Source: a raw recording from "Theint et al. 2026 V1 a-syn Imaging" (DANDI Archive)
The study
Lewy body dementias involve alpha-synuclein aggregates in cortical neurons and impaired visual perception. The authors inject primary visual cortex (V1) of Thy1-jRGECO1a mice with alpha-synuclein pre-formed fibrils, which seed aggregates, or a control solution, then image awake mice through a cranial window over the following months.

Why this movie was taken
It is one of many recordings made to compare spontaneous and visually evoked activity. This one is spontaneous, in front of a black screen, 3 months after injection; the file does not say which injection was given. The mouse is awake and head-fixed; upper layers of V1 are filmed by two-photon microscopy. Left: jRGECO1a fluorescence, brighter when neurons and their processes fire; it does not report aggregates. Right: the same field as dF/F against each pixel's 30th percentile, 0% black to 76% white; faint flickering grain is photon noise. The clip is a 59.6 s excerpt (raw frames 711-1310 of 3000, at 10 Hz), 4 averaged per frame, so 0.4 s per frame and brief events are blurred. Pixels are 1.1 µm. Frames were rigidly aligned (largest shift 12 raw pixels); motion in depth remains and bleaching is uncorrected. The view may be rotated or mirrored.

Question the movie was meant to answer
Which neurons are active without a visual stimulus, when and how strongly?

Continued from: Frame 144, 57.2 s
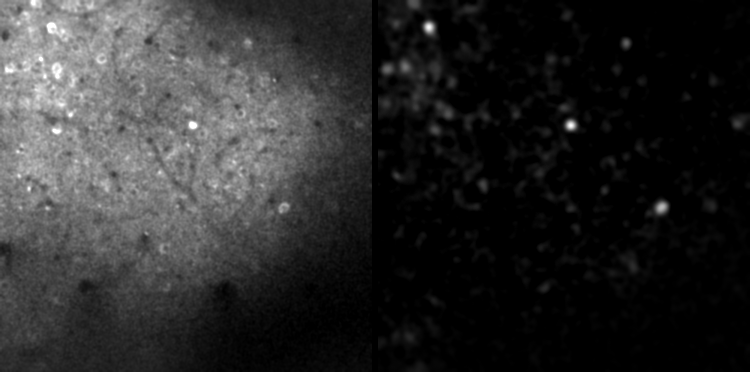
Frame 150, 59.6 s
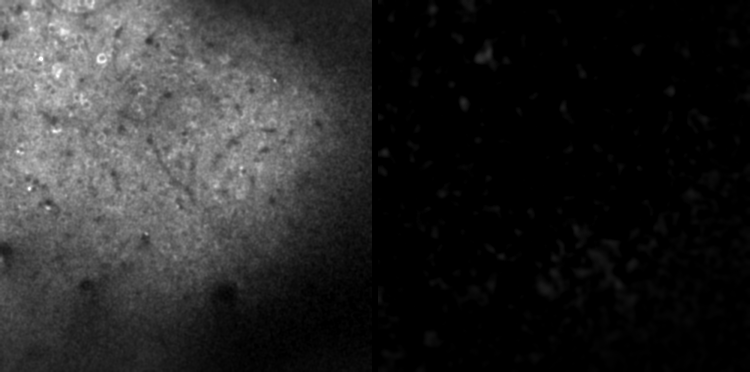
The network fires one last relay, which gathers into a broad, partly synchronous episode and then falls silent. By 57.6 s the three neurons active at 57.2 s have faded sharply and a right-hand cell takes over. At 58.0 s it peaks, a neuron above and left of centre jumps to the display limit, and neuropil rises moderately over much of the field. By 58.4 s the latter's upper neighbour and another right-hand cell join it at the limit while the first right-hand cell fades. The forked vessel stays in clear view throughout, so this recruitment is probably a real response to shared input.

The two neurons above and left of centre then decline in steps, the lower one last, through 59.2 s, and the second right-hand cell follows a similar course, still strong at 58.8 s and near baseline at 59.2 s. Such declines outlast the sensor's own decay, so spiking probably tapered off rather than stopping at once. The upper neuron keeps its ring at 59.6 s with dF/F near baseline, as expected when spiking stops and calcium is cleared. Across the field the neuropil has sunk about 6% below its usual level with the cell pattern unchanged, so the final silence is probably real, although the compact bright spots are also slightly dimmer here and a little focus drift may add to it.

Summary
Pyramidal neurons in upper V1 fire without a visual stimulus, probably driven by recurrent cortical input, with some input tied to arousal or movement. Spikes admit calcium, jRGECO1a binds it, and the signal clears quickly (half-decay about 0.11-0.18 s in V1 of other Thy1-jRGECO1a mice, PMC6181368), so a cell that stays bright for a second is still spiking. Over the minute, different small groups of neurons took turns, separated by lulls. One neuron dominated at 0.0-0.4 s. Partly synchronous episodes with rising neuropil followed at 8.0, 11.2 and 18.8 s, the last being the clearest sign of shared input, and a weaker wave at 20.4-20.8 s coincided with a change of focal plane. A lull ran from 22.8 to 28.0 s, and a brief event at 28.4-28.8 s ended within 0.4 s, partly blurred by focus. From 31.6 to 36.8 s strong, scattered bursts returned, those at 32.0-33.2 s over dark neuropil, which suggests local or cell-specific drive. A left-side group fired for over a second from 39.2 s as neuropil climbed, with a last burst at 41.6 s. Activity sank to its minimum at 49.6-50.0 s, when the whole neuropil fell 13-15% below its usual level, rebounded by 50.8 s and passed between cells, partly obscured by tissue movement at 52.8-55.6 s, until a last broad episode at 58.0-58.4 s. By 59.6 s almost nothing remained above baseline.

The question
Partly. The movie shows that spontaneous firing is sparse, spread across the field and shared among changing neurons. Well-supported cases include the upper-left neuron (18.8, 39.2 and 58.0 s), the ring-shaped neuron above and left of centre (10.8-11.2 s), the rightmost cell (11.2-12.4 s), the lower ring cell (32.8, 34.8 and 35.6 s), the compact left-hand cell (32.0, 34.0 and 36.8 s), the top-edge neuron (41.2 s) and the left-hand neuron (50.8 s). Strength is only relative: the strongest cells reach the 76% display limit, and dF/F does not give spike counts. Black in the dF/F panel means at or below each pixel's own 30th percentile, not zero calcium. Timing is limited to 0.4 s. Depth motion makes other onsets and losses uncertain, above all at 52.8-55.6 s, and can hide active cells. With no comparison and an unknown injection, the movie says nothing about alpha-synuclein's effect.

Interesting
The tissue appears to rest in two recurring positions. One set of visible cells holds at about 13-20 and 31.6-40 s, another at 20.8-31 and much of 43-52 s, and the second has about half as many bright cells per frame (2.5 against 4.9). The two long lulls fall in it. I am confident that the positions recur, but not of the cause: the animal may change posture and arousal together, or the second plane may simply hold fewer active cells. Running and pupil records, a calcium-insensitive second fluorophore and volumetric imaging could separate them.

The neuropil falls and recovers by 10-20% within a second (47.2, 49.6-50.8 s) while compact bright spots beside it keep their brightness. Single-step rises and falls of nearly 8-11% also occur in two other recordings, one of them with very steady focus, so these swings are probably real changes in shared activity and not optical dimming. Simultaneous field potential recordings would test this.

Those compact spots stay bright in raw fluorescence from start to end with mostly weak dF/F. The most likely reason is jRGECO1a trapped in lysosomes, where it is bright but unresponsive (PMC4846379, PMC6181368); high resting calcium is less likely, since they ignore the surrounding activity. Lysosomal and phospho-alpha-synuclein staining of the same cells would help.

A right-hand neuron and a lower-left cell are raised together several times (weakly at 29.2 s, more clearly at 50.8 and 54.0 s). Their traces correlate at about 0.4 over the clip, more than in any time-shifted comparison, but the pair was picked by eye and one coincidence falls while the tissue moves. This could be a recurring ensemble or a returning focal plane. My confidence is low; shuffle tests on depth-corrected traces across all 3000 frames could decide.

